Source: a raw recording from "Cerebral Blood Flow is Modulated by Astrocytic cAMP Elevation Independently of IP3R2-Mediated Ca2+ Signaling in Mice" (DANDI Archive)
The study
Astrocytes wrap the brain's blood vessels. The authors ask whether raising astrocyte cAMP changes vessel diameter, and whether that needs calcium release through IP3R2. In test mice, cortical astrocytes express bPAC, a bacterial enzyme that makes cAMP under blue light.

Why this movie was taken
It is one of many recordings, from a control mouse (comparison for the bPAC mice; what the control received instead is not stated). Male C57BL/6j, about 10 weeks, ketamine-xylazine anaesthesia. Somatosensory cortex is seen from above with a one-photon macroscope. A red astrocyte calcium indicator brightens as calcium rises; vessels are dark; single cells are not resolved. Left: fluorescence, fixed contrast. Right: smoothed change from the first 14 s (mid-grey none, white +20%, black -20%). Blue light is on from 14.2 to 15.2 s; the even flash then is light leaking into the camera. The clip runs 0 to 89.4 s, 150 frames about 0.6 s apart, each averaging 3 raw frames (450 of 1600 used). No scale; orientation uncertain. Motion and bleaching are uncorrected; blood volume, movement and bleaching also change brightness.

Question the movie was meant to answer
Does brightness over the cortex or its vessels change around a blue-light pulse in a control mouse and, if so, when and where?

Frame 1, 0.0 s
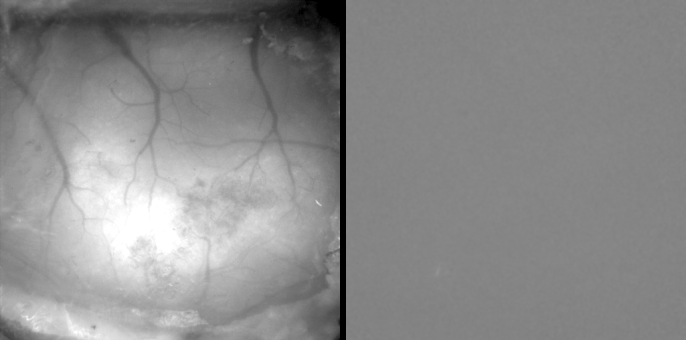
The cortex here is a sheet of neurons, astrocytes and vessels. Pial vessels absorb light and stand out dark against the pooled glow of a calcium indicator in astrocytes, whose endfeet wrap vessels in the tissue. In other work, receptor signals release astrocyte calcium through IP3R2, and endfeet can influence vessel tone; cAMP is a second, less understood messenger. In test mice, blue light drives bPAC to make cAMP. This control presumably lacks working bPAC, so it tests what the light pulse does by itself, such as direct effects on vessels or, as known for red indicators built on mApple but not mRuby (PMC4846379), on the indicator itself.

The cortex is at rest before the pulse. Branched vessels taper from a broad dark trunk along one edge, possibly a venous sinus, but artery and vein cannot be told apart securely. Brightness is strongest in one central patch, which probably reflects indicator expression, illumination or tissue clarity rather than a local calcium rise, because the change map is almost flat there and over the vessels. Flatness means this moment differs from the 14 s average by nearly the same small amount everywhere, about 0.9% above it, not that calcium is low. Ketamine-xylazine probably helps keep it quiet, since xylazine curbs the noradrenaline release that normally drives large astrocyte calcium rises.

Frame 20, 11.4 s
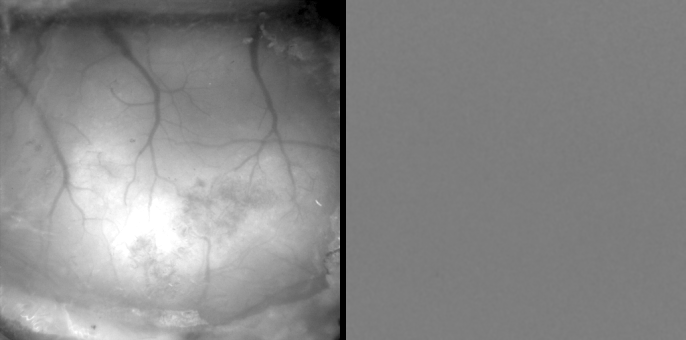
The cortex stays at rest through these last seconds before the pulse: no patch of astrocytes brightens, no wave crosses the tissue, and the pial vessels keep the same course and apparent width. The only clear trend is a slight dimming of about 1.2%, nearly even across the cortex, from 0.9% above the baseline average to 0.4% below it, with no starting point. Averaged along their length, the pial vessels dim about 0.1% less than the tissue beside them, too little to see in any one frame but already a slow gain in relative brightness.

Bleaching of the indicator under steady excitation would cause the shared decline, and a small shared fall in astrocyte calcium or rise in blood volume cannot be excluded. A calcium wave would be expected to start somewhere and spread, and a dilating artery to darken along its own edges; neither is seen, though changes in single astrocytes or endfeet could be lost in the pooled signal. This sets the reference for the pulse: a slow decline afterwards, or a slow gain in vessel brightness at the same rate, could simply continue this drift, whereas an abrupt change or a new rate would need another cause.

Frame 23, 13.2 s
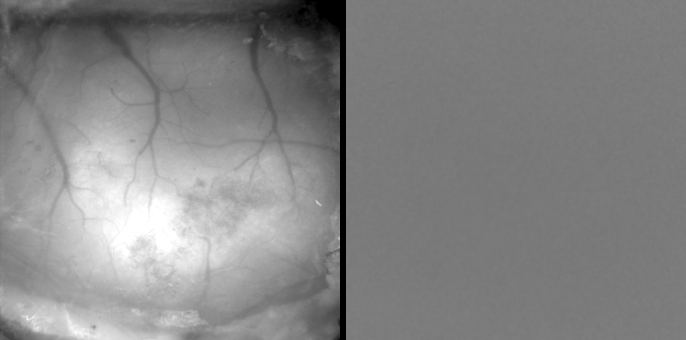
The cortex is still at rest a second before the blue light, and no astrocyte patch or vessel has begun a response of its own. The pooled astrocyte signal slips slightly further, by perhaps 1% or less, so the change map now lies just below its baseline average, broadly across the cortex and without tracing any vessel. The pial branches keep their course and apparent width.

This dip seems a little quicker than the earlier drift. If so, bleaching alone fits less well, because it normally slows or stays steady under constant excitation. A small shared rise in blood volume, which absorbs more light, or a slight fall in astrocyte calcium could add to it, as could a flicker in the excitation light; one indicator channel cannot separate these. Slow blood-volume oscillations are known in anaesthetised cortex, but less than two seconds is too short to show one here. Because it precedes the pulse, this dimming cannot be caused by blue light, and it sets the size of spontaneous change that a real response must exceed.

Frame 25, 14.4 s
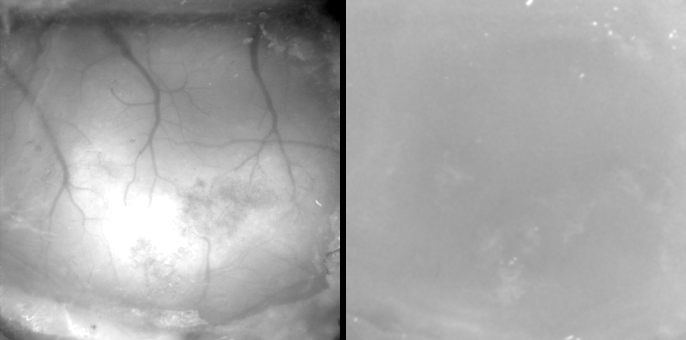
The cortex is now under blue light, and the step it produces cannot be read as an astrocyte response. The change map jumps within one frame from just below baseline to roughly 6-7% above it across cortex and vessels together, with no starting point or spread. Astrocyte calcium in other work usually takes about a second or more to rise, and not everywhere at once. Leaked blue light explains this better: added light makes a larger percentage change where fluorescence is weak, and the step is about 5-6% over the brightest cortex and 9% at one dim margin. The brightest specks and patches probably scatter it. A faint rise just before, with traces of the same specks, is the pulse's onset caught in averaging.

Even added light does not account for all of it. Some 60% of the step scales with the tissue's own brightness, as blue light scattered from the tissue, direct excitation of the indicator or its photoactivation would. The pial branches keep their course and apparent width, though arterial muscle has barely had time to respond. The test comes at light-off: leak should vanish at once, whereas photoactivated indicator might fade more slowly and a calcium or vessel response could outlast the pulse.

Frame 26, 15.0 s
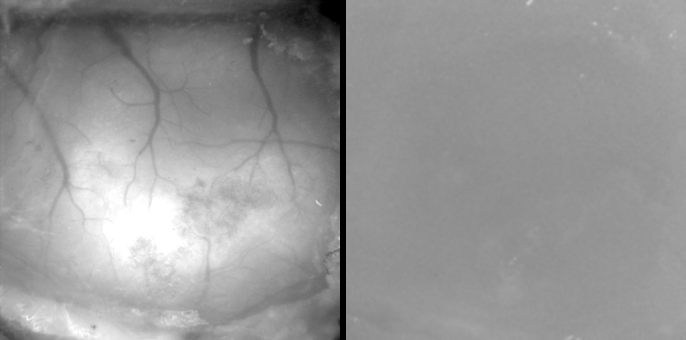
The cortex gives no sign yet of a calcium or vessel response. The blue-light step is already falling, from roughly 6-7% to about 3% above baseline, over tissue and vessels together. This frame probably averages raw frames from both sides of light-off, so much of that remainder must be leak, and a fall this fast and simultaneous would be odd for astrocyte calcium, which usually takes seconds to decline.

The two parts of the step do not fall together. The added light, with its specks and hazy patches, drops to about 40% of its previous size, while the part proportional to the tissue's own brightness keeps about 65%. This supports a second component carried by the indicator. Photoactivated red indicator would lag the light in this way without any calcium rise: in the mApple-based R-GECO1 the photoactivated state decays with a half-life of about 0.6-0.9 s (PMC3586699). The indicator used here is not named, and calcium shared across the tissue is not excluded. The pial branches keep their course and apparent width. Frames fully after the pulse should show whether any excess persists.

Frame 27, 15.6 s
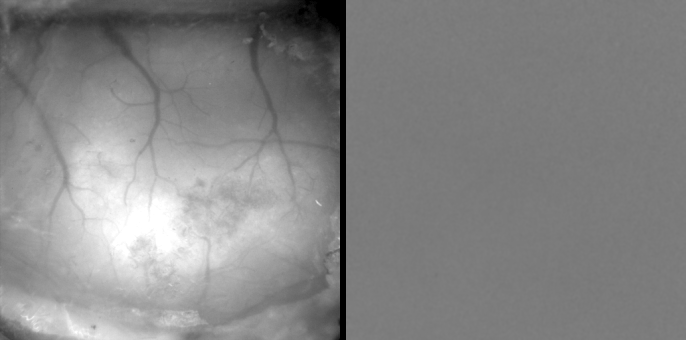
The cortex is back at its pre-pulse level once the blue light is off, with no lasting rise in the pooled astrocyte signal. The step, still about 3% above baseline in the last frame, has all but gone, and the change map now lies evenly about 0.7% below baseline, within about 0.2% of where it sat before the pulse. The scattered specks have vanished too, as leak should at light-off.

A remnant of a few tenths of a percent could still be hidden here, because the earlier drift would have carried the cortex slightly lower by now. That allows direct excitation by blue light, which ends with the light, as well as photoactivation that is nearly spent. A tissue-wide calcium rise would be unlikely to clear so fast.

The pial branches keep their course and apparent width, and no vessel outline appears in the map. That excludes only a large immediate response: arterial muscle and slower astrocyte calcium signals often need one to several seconds, so the informative window is just opening.

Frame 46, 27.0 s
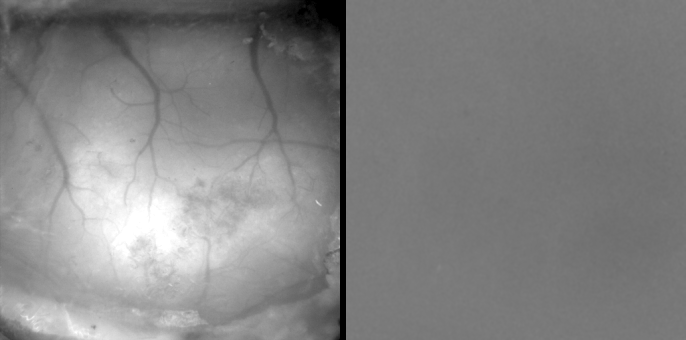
The cortex shows no astrocyte calcium rise above its resting level in the roughly 12 s after the pulse. It dims by about 0.5% in the first 2 s, from 0.7% to 1.2% below baseline, faster than the later decline, as a last trace of photoactivated indicator would if it were fading. It then almost levels off, reaching only 1.4% below by 27 s. No patch brightens and no wave crosses the tissue.

The two sides of the cortex now part. From about 18-19 s, some 3-4 s after light-off, the side with the forked lateral tree and the patch beside the lower vessel keep dimming and end about 0.7% below the centre, while the centre and opposite side stay level. Uniform bleaching cannot do this. Blood volume may have risen in unresolved vessels on one side, or something may have offset bleaching on the other: less blood, a slight calcium rise, focus or illumination. The delay would suit light-driven dilation of arterioles, reported under ketamine-xylazine without astrocyte calcium (PMC5290324), but another recording of this mouse with a 1 s pulse lacks it, so a spontaneous fluctuation is at least as likely.

The pial vessels keep their apparent width. Their relative brightness has crept up to about 0.2% above the tissue, with the lateral tree faintly outlined, at the pre-pulse rate.

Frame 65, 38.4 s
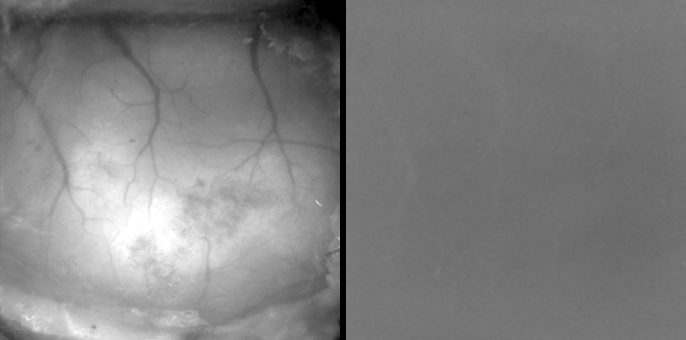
The cortex dims again after its pause, from about 1.4% to 2.2% below baseline, with no astrocyte patch brightening or wave. The change starts around 31-32 s, when the centre and the side away from the forked tree, level since about 17 s, begin to fall at about 0.13% per second, faster than before the pulse. The deeper dimming that began around the forked lateral tree therefore now extends across the central cortex; the margin near that tree has dimmed as much, and the opposite margin lags. A pause followed by faster loss is not simple bleaching. Whatever held the central signal up, perhaps lower blood volume or a small focus or illumination change, is probably being lost; a slight, shared calcium signal that fades is possible but shows no starting point.

The pial trunks become visible to the eye from about 29-31 s as faint lines that have dimmed less than the tissue beside them, by 0.3-0.4%. Their relative brightness was already growing and keeps the pace it had before the pulse, wavering by about 0.1% over several seconds. No width change is visible. Bleaching over a constant background, slight narrowing, or better-oxygenated blood in veins could all contribute. Endfoot calcium is a weaker candidate, since nothing rises above baseline. A trend that predates the light cannot be assigned to the pulse.

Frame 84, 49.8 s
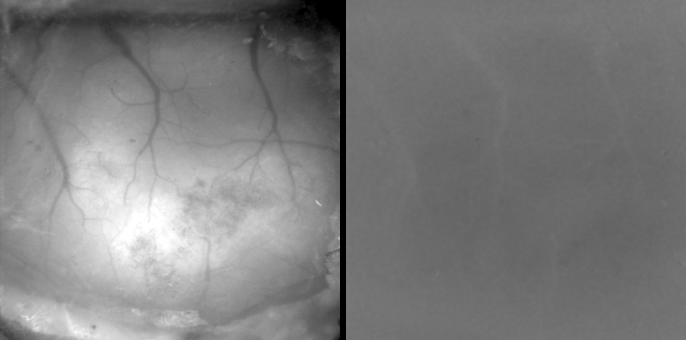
The cortex continues its decline, from 2.2% to 3.1% below baseline overall and from 2.4% to 3.6% in the centre, with no astrocyte patch brightening and no wave up to 35 s after the pulse. The loss is uneven in time: quick until about 45 s, including a drop of about 0.4% in one frame at 39.6 s, then slower. The centre catches up with the patch beside the lower vessel, whose lead shrinks from about 0.7% to 0.1% by 48 s. The split between the two sides was thus largely temporary, which suits a slow fluctuation in blood volume, focus or illumination laid over bleaching better than permanently uneven bleaching alone.

The pial trunks separate more clearly from the tissue, their relative brightness growing from about 0.35% to 0.5%. They waver slightly, dipping near 42 s and 47 s, but never fade away. The swings take several seconds, and each frame averages 0.6 s, so heartbeat and rapid breathing are unlikely causes; slow vessel tone or a slow focus change fits better. The cortex as a whole has hardly moved sideways. Non-bleaching background light, a larger share of the signal over dark vessels, could make the contrast grow as the indicator bleaches. No width change is visible, and nothing ties the trend to blue light.

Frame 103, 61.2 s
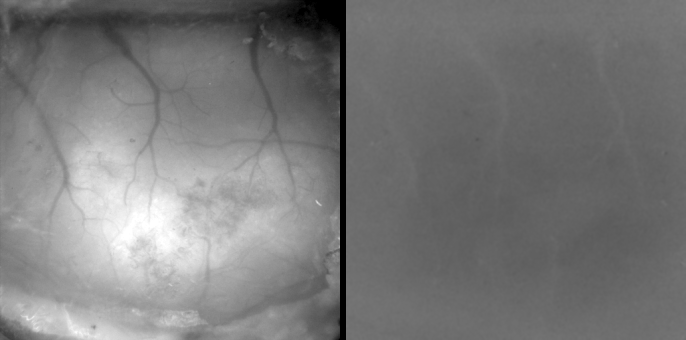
The cortex still shows no astrocyte calcium rise 46 s after the pulse: its pooled signal sinks from 3.1% to 4.0% below baseline, or from 3.6% to 4.7% in the centre, with no patch brightening and no wave. The loss, slight until 53 s and steadier afterwards, averages about half the pace of the 30s and early 40s and suits bleaching. The patch beside the separate lower vessel remains slightly darker than the centre, while the neighbouring mottled area lags. Because that difference follows fixed features of the tissue, it probably reflects uneven indicator, illumination or background, although local blood volume could contribute.

The pial trunks weaken by about a fifth around 55 s, recover within 1-2 s, and by 61.2 s stand about 0.6% above the tissue, when one lateral trunk shows its fork. A growing background share alone would not dip and return, so a small fluctuating cause must add to it: slow changes in vessel tone, oxygenation or focus. The slow growth is the larger part, and it keeps the rate it has had since before the pulse. No width change is visible, and nothing about the timing points to the blue light.

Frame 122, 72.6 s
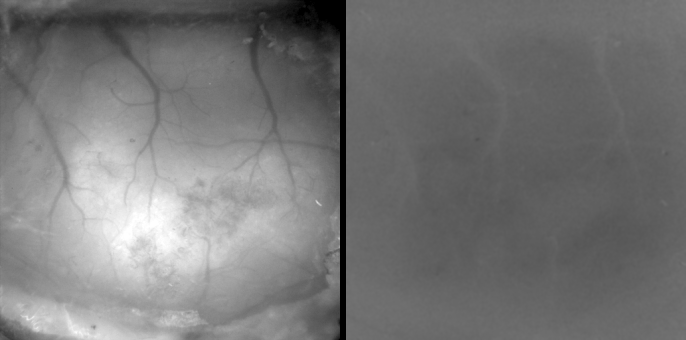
The cortex stays quiet to 57 s after the pulse: no astrocyte patch brightens and no wave crosses. The pooled astrocyte signal loses another 0.7%, ending 4.7% below baseline overall and about 5.4% below in the centre. The central cortex and the patch beside the lower vessel remain the darkest, so uneven bleaching is still the simplest main cause.

The pial trunks stay visible on the change map throughout and hold about 0.6-0.7% above the tissue, with only small wavering. By 72.6 s a small side branch of the central trunk and the vessel crossing toward the lateral tree also show faintly. This favours a slowly building component over the fluctuations. Its spread to vessels of different size and course suits a growing background share over anything that absorbs light, rather than constriction of arteries alone. A shared change in blood volume or oxygenation remains possible. No width change is visible, and nothing dates this to the blue light.

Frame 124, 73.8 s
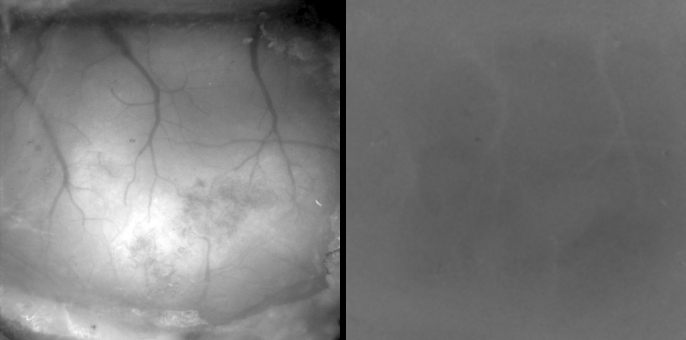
The cortex did not visibly change state over these 1.2 s. The pooled astrocyte signal holds about 4.7-4.8% below baseline, and no patch brightens and no wave crosses 58-59 s after the pulse. Any further bleaching over so short a time would be too small to see.

The pial trunks keep their course and apparent width and stay faintly brighter than the cortex beside them on the change map, by an unchanged 0.65-0.7%. A distal branch of the central trunk and the fork of the lateral tree may look a little easier to follow by 73.8 s, but such differences are no larger than the scatter between neighbouring frames, so they do not show a response spreading along the vessels. Arterial muscle usually changes diameter over seconds, so noise is the likelier source on this timescale. A growing background share remains a reasonable guess for the slow component, and this interval does not test it.

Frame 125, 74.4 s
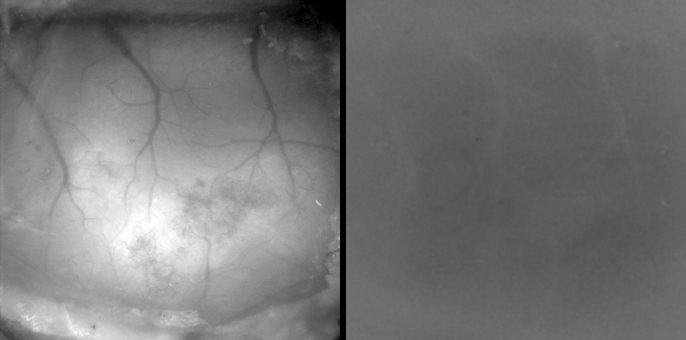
The cortex dims slightly as a whole in this 0.6 s. The pooled astrocyte signal drops about 0.4% in one frame, to 5.1% below baseline, nearly 60 s after the pulse; usual frame-to-frame changes are about a quarter of that. The whole field shares the drop, somewhat more strongly in the central cortex than at the far margin. Astrocyte calcium and blood volume would be unlikely to change everywhere within half a second, so a flicker of the excitation light or a small movement is more probable, though one channel cannot tell. No patch brightens and no wave starts.

The pial vessels keep their course and apparent width, and they darken together with the tissue: their relative brightness stays about 0.65%, in the central trunk, the lower vessel and the lateral tree alike. Any apparent fading of the vessels therefore reflects the darker field rather than a change in the vessels, and the slow vascular component continues unaltered through it.

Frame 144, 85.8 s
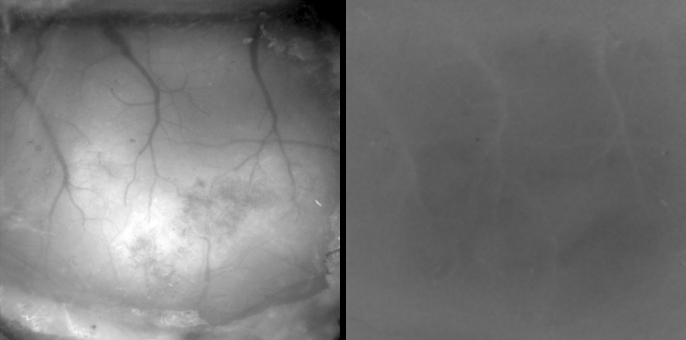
The cortex remains quiet to about 70 s after the pulse: no astrocyte patch brightens and no wave crosses. The pooled astrocyte signal regains about 0.3% within 1.2 s of the dip at 74.4 s, then drifts down to 5.1% below baseline overall and about 5.9% in the centre, with the margins still lagging. The quick recovery suits a passing change in light or position. The slower decline that follows suits bleaching, though blood volume could modulate it.

The pial trunks step up slightly in relative brightness, from about 0.65% to 0.75% by 76.2 s, and hold it with small wavering to 85.8 s, when a side branch of the central trunk, the crossing vessel and the lower vessel are also traceable. A growing background share is now less complete as an explanation: a small fixed dark spot beside the central trunk has dimmed about 2% more than its surroundings, whereas background should make it lag as the vessels do. The cortex as a whole has hardly shifted, so this spot probably changed locally. Reduced blood absorption in the pial vessels, from oxygenation or slight narrowing, remains possible. No narrowing is visible by eye, although profiles across many vessels average about 2% narrower than at the start. The gradual growth of the contrast does not implicate blue light.

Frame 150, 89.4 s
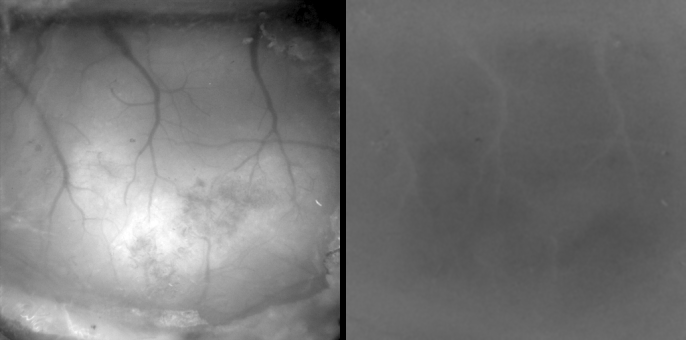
The cortex ends the clip quiet, 74 s after the blue light, with no astrocyte patch brightening and no wave. The pooled astrocyte signal still slips a little, to 5.4% below baseline overall and about 6.2% in the centre, so bleaching has slowed but not stopped.

The pial trunks stay traceable, about 0.8% above the tissue, while the finer branches and crossing vessel are only just visible. A lasting sideways shift is an unlikely cause, since the cortex has moved by a few hundredths of a pixel. Slow loss of focus is also unlikely: it would broaden the vessels as it weakened them, whereas they have lost about 7% of their depth and appear about 2% narrower. Background light can explain the lost depth but not, if uniform, the narrower outline. Slight narrowing, less absorbing blood or uneven bleaching across the vessels may add to it; other control recordings show narrowing in some and slight widening in others.

In this control, then, the pulse produced a step that ended with the light, and no detectable astrocyte calcium rise followed. The vessel contrast has grown at nearly the same rate since before the pulse, so it is not a response to blue light. Lateral cortex dimmed relative to the centre for some 20-30 s from 3-4 s after light-off, which one trial cannot link to the light. Small diameter changes or calcium confined to endfeet could have gone unseen.

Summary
Astrocytes in this cortex contribute a pooled calcium-indicator glow, and blood in the pial vessels absorbs light and appears dark. In other work, astrocyte endfeet can influence vessel tone through calcium; cAMP is the second messenger tested here, and this control presumably lacks working bPAC.

The cortex was quiet before the pulse, drifting down by about 1.7% (0-13.2 s). Under blue light the whole field stepped to 6-7% above baseline (14.4 s), was about 3% up at 15.0 s, and was back just below baseline by 15.6 s. Such speed suits leaked light, with a part that scales with the tissue's own brightness and lags slightly, probably photoactivated indicator. The cortex then dimmed unevenly: the side with the forked lateral tree fell from 18-19 s, the centre paused until about 31 s and then caught up. By 89.4 s it was 5.4% below baseline overall and about 6.2% in the centre. The pial vessels dimmed less than the tissue beside them, by a difference that grew steadily from before the pulse to about 0.8%. No astrocyte patch brightened, no wave crossed, and no vessel visibly changed width.

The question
The movie answers this partly. Brightness does change around the pulse: an abrupt step over cortex and vessels together (14.4 and 15.0 s) that is essentially gone by 15.6 s, with perhaps a few tenths of a percent fading by 17.4 s. Leaked light and an effect on the indicator explain it. No astrocyte calcium rise above rest follows to 89.4 s; a patch brightening by 1% for several seconds would have stood out, though a slow, widespread rise under 1% could hide in the uneven decline. The growing vessel contrast is not a response, because its rate before the pulse predicts its size at the end. One later change has suggestive timing: from 3-4 s after light-off, cortex around the lateral tree dims by about 0.7% relative to the centre, until about 31 s, and the difference is mostly gone by 48 s. Light-driven dilation of arterioles could do this (PMC5290324), but another recording of the same mouse with a 1 s pulse does not show it, so it cannot be assigned to blue light. Small diameter changes or calcium confined to endfeet are not excluded.

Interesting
1. Pial vessels dim less than neighbouring cortex, at about 0.01% per second from before the pulse onward. A constant background under a bleaching indicator could do this; a sideways shift or loss of focus is unlikely, as the cortex barely moved and the vessels did not broaden. Less absorbing blood or a narrowing of about 2% may contribute. I am confident of the pattern, not of the cause. Two-wavelength reflectance and two-photon diameter measurements would separate these.

2. The cortex splits from about 18-19 s: the side with the lateral tree dims while the opposite side holds level, and the two converge again by about 48 s. Blood volume might rise on one side, or focus, illumination or slight calcium might hold up the other; confidence in the cause is low. Repeated trials with and without blue light, and blood-volume reflectance at an isosbestic wavelength alongside a calcium-insensitive red fluorophore, would test this.

3. Astrocytes show no spontaneous waves or patches over 89 s. Ketamine-xylazine may suppress noradrenaline-driven calcium, or pooled imaging may miss single cells. I am fairly sure that nothing large occurred, but unsure why. Recording the same mouse awake, with startle as a positive control, would show whether the indicator can report such activity.

